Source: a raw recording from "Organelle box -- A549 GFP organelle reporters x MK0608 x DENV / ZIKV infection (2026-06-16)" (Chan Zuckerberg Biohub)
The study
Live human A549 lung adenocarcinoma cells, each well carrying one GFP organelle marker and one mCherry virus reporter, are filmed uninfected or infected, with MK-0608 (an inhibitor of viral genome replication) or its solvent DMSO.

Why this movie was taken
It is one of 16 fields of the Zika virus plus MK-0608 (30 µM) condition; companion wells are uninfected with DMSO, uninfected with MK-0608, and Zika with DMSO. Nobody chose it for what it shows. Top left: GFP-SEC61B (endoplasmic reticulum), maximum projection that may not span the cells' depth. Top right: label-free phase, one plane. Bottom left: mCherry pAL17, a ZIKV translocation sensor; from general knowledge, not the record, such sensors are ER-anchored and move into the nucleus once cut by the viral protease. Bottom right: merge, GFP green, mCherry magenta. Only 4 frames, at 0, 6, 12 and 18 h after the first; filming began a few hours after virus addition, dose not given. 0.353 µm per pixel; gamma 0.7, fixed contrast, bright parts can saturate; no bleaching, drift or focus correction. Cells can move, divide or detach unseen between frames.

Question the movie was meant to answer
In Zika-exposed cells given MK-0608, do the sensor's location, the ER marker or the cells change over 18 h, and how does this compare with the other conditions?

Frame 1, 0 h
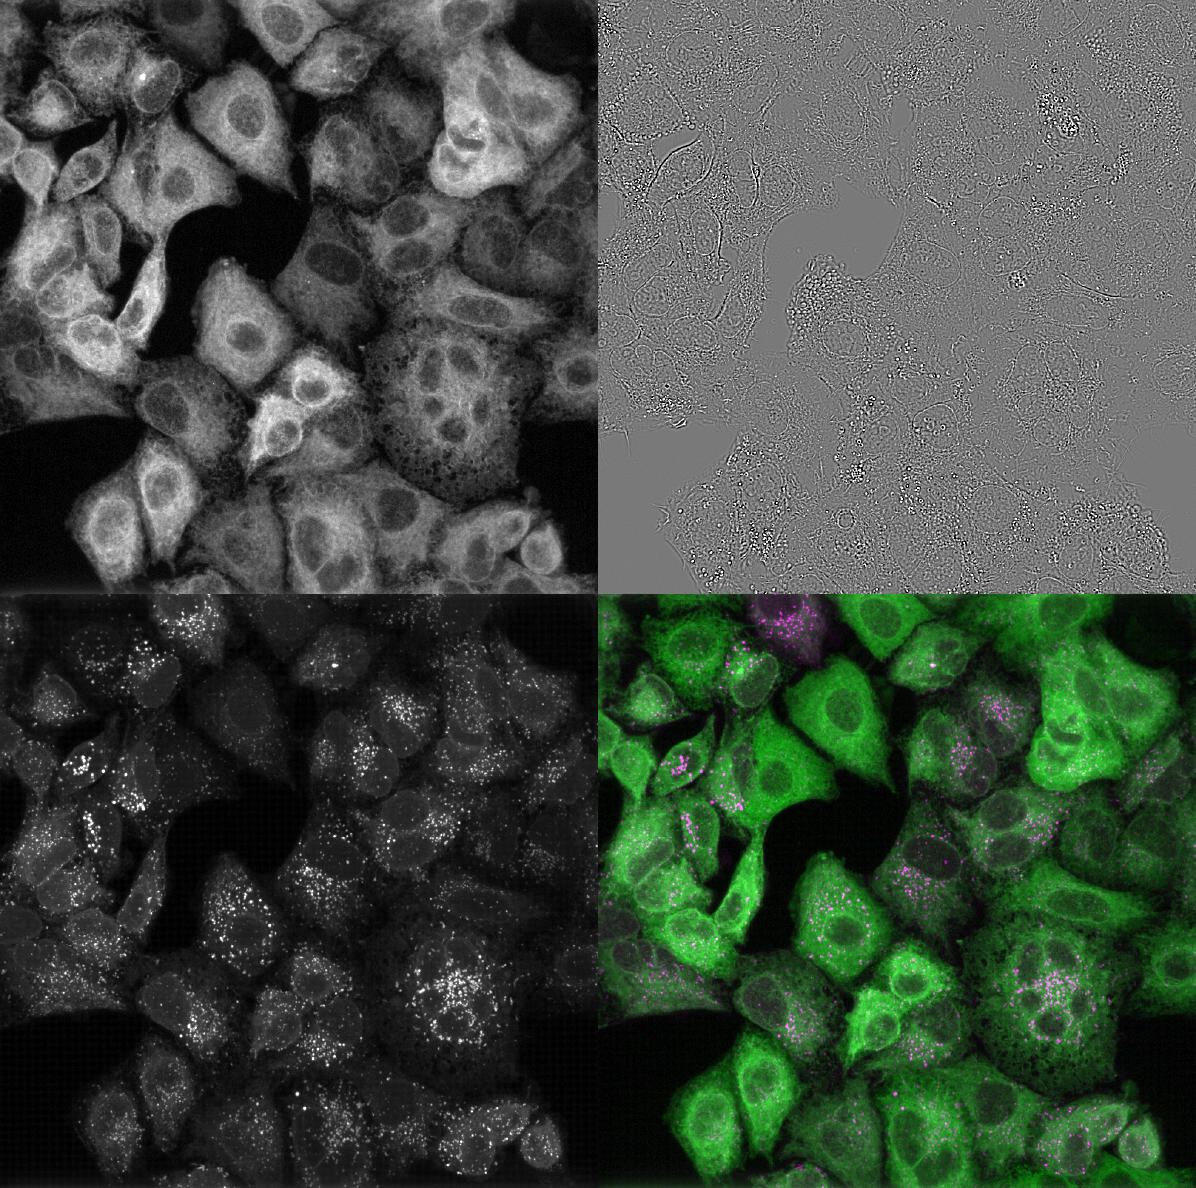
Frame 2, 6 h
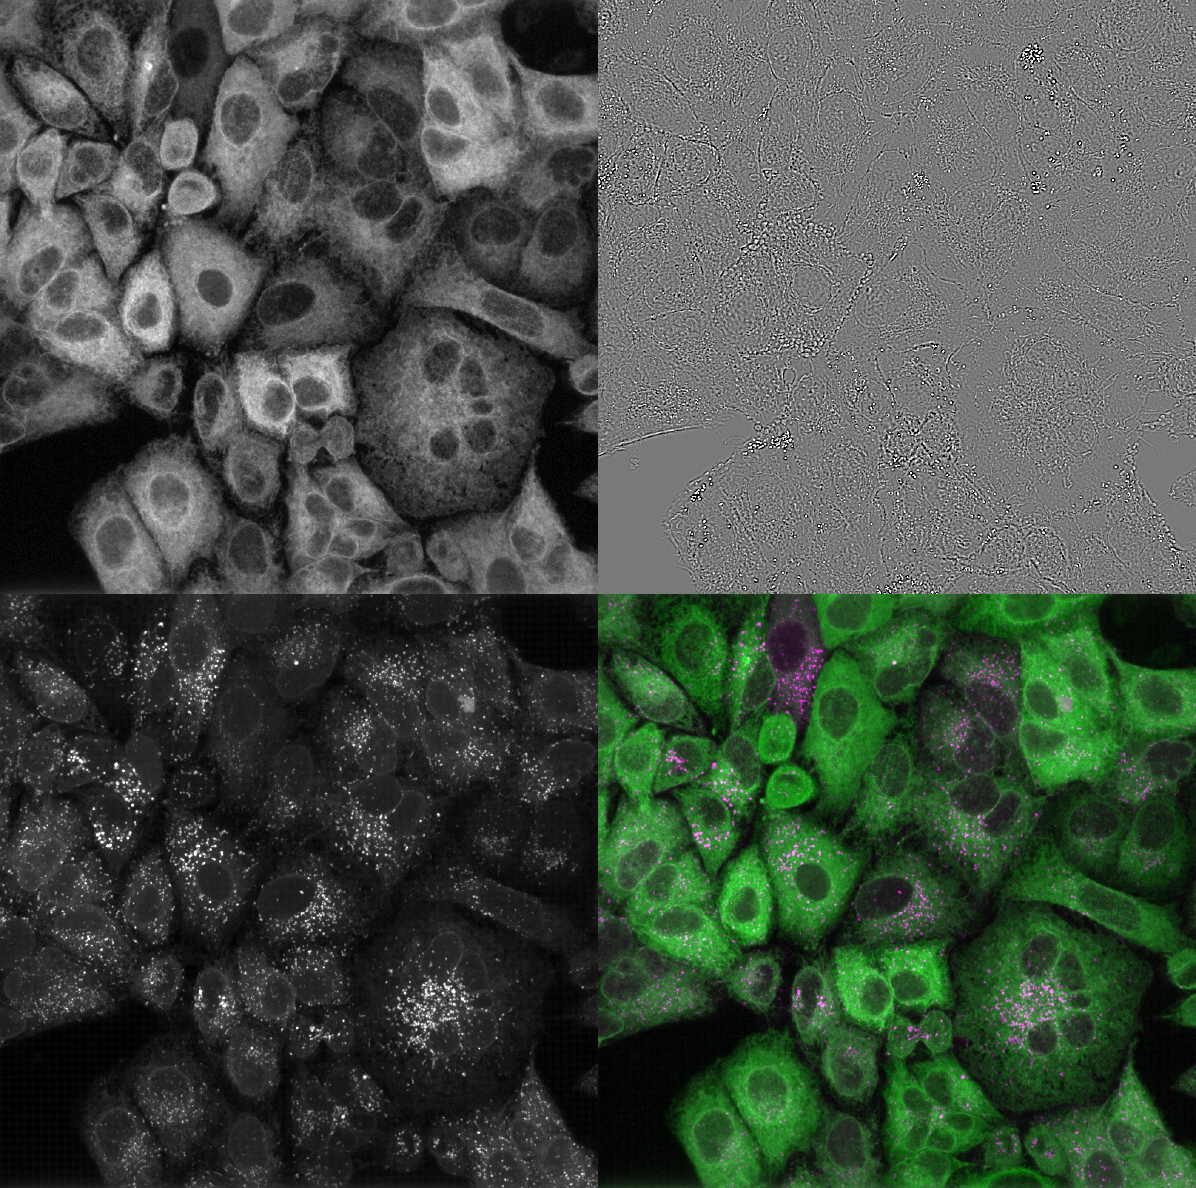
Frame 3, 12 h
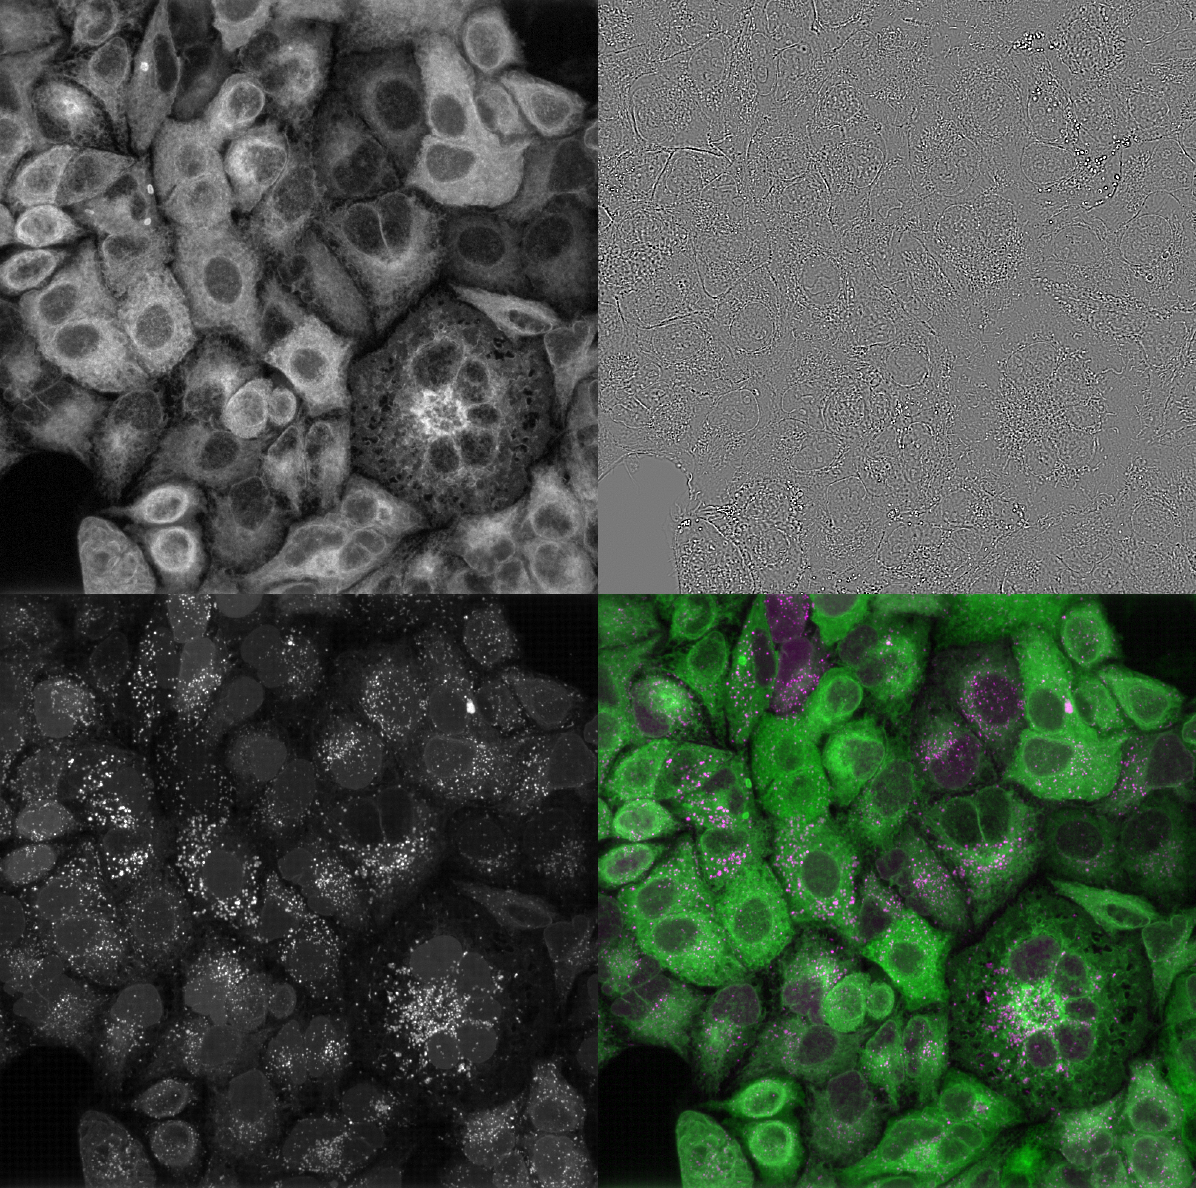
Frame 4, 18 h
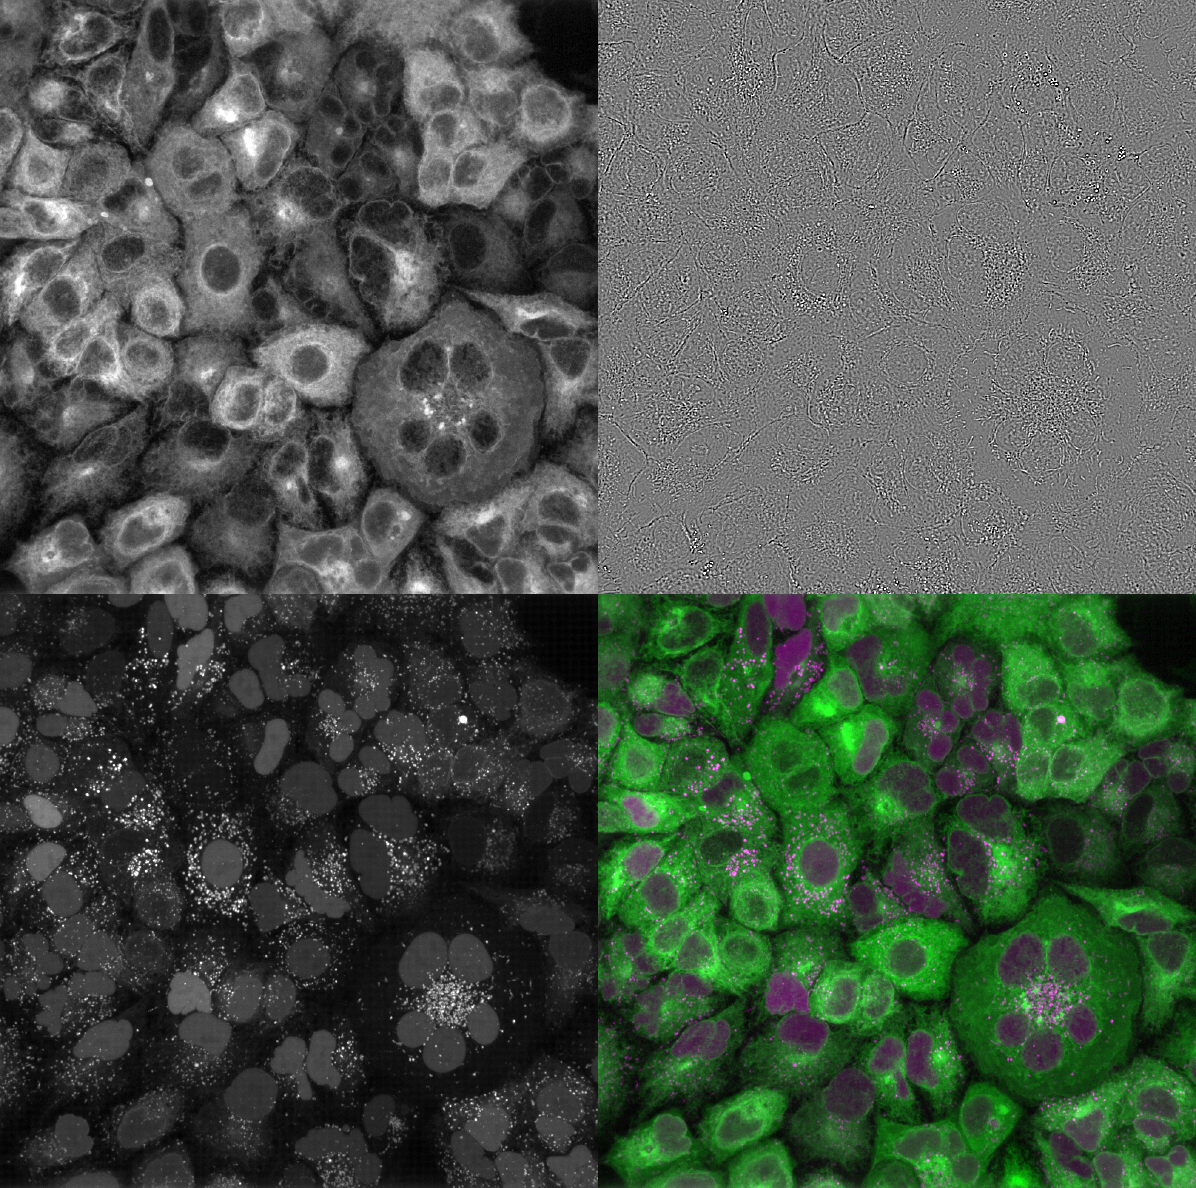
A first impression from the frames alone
Nuclear sensor rises late and steeply despite MK-0608. Seen: nuclei are almost all unfilled at 6 h, a minority are weakly filled at 12 h, and most are filled more strongly at 18 h, while the ER-bound sensor fades. Inference: if blocked incoming genomes were only translated once, protease should appear early and then level off or decline, unless protease and fragment are very stable. A late rise with loss of the anchored pool fits delayed replication that escapes the drug at least as well. The movie alone cannot separate escape from slow accumulation of a long-lived fragment.

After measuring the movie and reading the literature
Zika sensor fills nuclei late despite MK-0608
In Zika-exposed lung cells in one well given the replication blocker MK-0608, the infection sensor entered about 45% of measured nuclei (40 of 89) at 18 hours, a level reached by 12 hours in the single untreated infected well, so infection is seen later but its cause is untested.

What would decide this cannot be done from these movies: no viral RNA or NS3, no polymerase-dead genome, no dose series, and one well per condition. So the late sensor signal is seen; its cause is not.

Sensors of this kind sit on the ER and release a nuclear fragment when a viral protease cuts them (record, a check, as general knowledge). In the Zika plus MK-0608 well, nuclei found from the ER channel alone have a nuclear/ring ratio above 1.5 in 3 of 65 cases at 12 h and 40 of 89 at 18 h, over two fields. Uninfected wells give 8 of 194 over all times. A second detector gives 0, 0, 6, 35 and 1, 0, 8, 36 filled nuclei in the two treated fields and none in uninfected frames. Of five followed nuclei, four rise clearly by number. The first reader's late and steep rise is therefore real. "Most nuclei" rests on the eye; the count gives 45%. Loss of ER-bound sensor is clear in the giant cell but not across D4_10.

The Zika plus DMSO well does the same sooner: 26 of 55 nuclei at 12 h and 19 of 45 at 18 h. Treated cells at 18 h are close to untreated ones at 12 h in share and in sensor level, though the filled-nucleus ratio is somewhat lower (3.91 against 4.24). ER masses near the nucleus are visible by 12 h without drug and by 18 h with it, but automatic counts put treated 18 h closer to untreated 6 h, so a uniform shift is not established.

I favour incomplete inhibition with some replication (about 0.6, inference). A translation-only yellow fever reporter plateaued by 7 h, and 30 uM is only a few times three of four Vero EC50s, but 23 times the fourth. Incoming genomes alone (about 0.2) are not excluded, since protease is catalytic and ER clustering does not need NS5 activity. Less virus in the single drug well (about 0.15) would look like a delay too. Toxicity is unlikely: drug without virus gives 2 of 94. Projection, gamma or bleaching could blur ratios but not fill nuclei in infected wells only.

The nearest paper, PMC4862633, already shows this compound acting on Zika at replication onset in Vero. What is left is a live per-nucleus record in A549. Practical value: do not assume the MK-0608 well is free of viral protease at 18 h.

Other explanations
R1. Incoming genomes translated only, with a stable protease and fragment (about 0.2). For: the protease is catalytic and the fragment may be long-lived, so signal can build late; a check shows ER clusters without NS5 activity. Against: almost no filling at 0-6 h, and a filled share equal to DMSO six hours earlier. Needs a polymerase-dead genome; not run.
R2. Well D4 received less effective virus or infection started later, so the later timing is not a drug effect (about 0.15). For: one well per arm. Against: nothing in these movies. Needs replicate wells; not available. It would still mean the drug failed to block infection.
R3. Drug toxicity, division or stress (<0.03). Against: drug without virus gives 2/94 nuclei above 1.5 over all times (B4_5).
R4. Bleaching, focus, projection or display artefact (<0.02). A maximum projection can lay ER signal over nuclei and blur the ratio, and gamma alters contrast (undone before measuring), but neither makes evenly filled nuclei only in infected wells. How the sensor channel was projected is not stated.
R5. Resistant virus (<0.03). Outgrowth within 18 h across 40/89 nuclei is unlikely (inference); not tested.

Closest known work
Nearest, PMC4862633 (opened, passages): 7DMA, the same compound, inhibits Zika in Vero with EC50 1.3-20 uM depending on assay; viral RNA starts at 10-12 h; drug can be added until about 10 h with little loss. Same drug and virus; other cells, bulk or endpoint assays. Left as new: only a live per-nucleus sensor record in A549, one well per arm.
PMC9640912 (opened, passages): ER-anchored protease reporter enters nuclei from about 8 h in dengue infection and keeps rising. Same principle; other virus, no replication inhibitor in what I read.
PMC7157815 (opened, passages): replication-defective yellow fever entry reporter, plateau by 7 h, persisting to 24 h. Other virus, cells and reporter, so only a guide.
PMC10754076 (opened, passages): Zika gathers ER near the nucleus in step with RNA from 16 h; NS proteins suffice and NS5 activity is not needed. No MK-0608 in what I read.
PMC12928577 (opened, passages): MK-0608 active against dengue 2 in all cell types tested, including A549.
PMC11271582, PMC6508626: abstracts only.

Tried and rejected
Absolute threshold on the opened sensor image failed: at 0.12 linear, uninfected cells gave 0.5-8.6% area per frame. Automated ER-cluster counts (k=2.0) gave C4 16/36/57/57 and 15/24/43/53, D4 11/13/19/34 and 11/3/5/21, controls 3-18; by this count D4 at 18 h is nearer to C4 at 6 h than at 12 h, which goes against a uniform 6 h shift. I tested a lag of ER condensation behind the sensor: 2.02 (D4 18 h) vs 2.11 (C4 12 h), p=0.58, but the metric separates poorly from unfilled cells, so it settles nothing. Uninfected false positives are not zero in the GFP-only method: A4_5 at 6 h 7/47 unfiltered, 3/21 filtered. Nuclei are not independent; p values are descriptive. My first draft's "most nuclei" and "supported delay" were narrowed after a check.

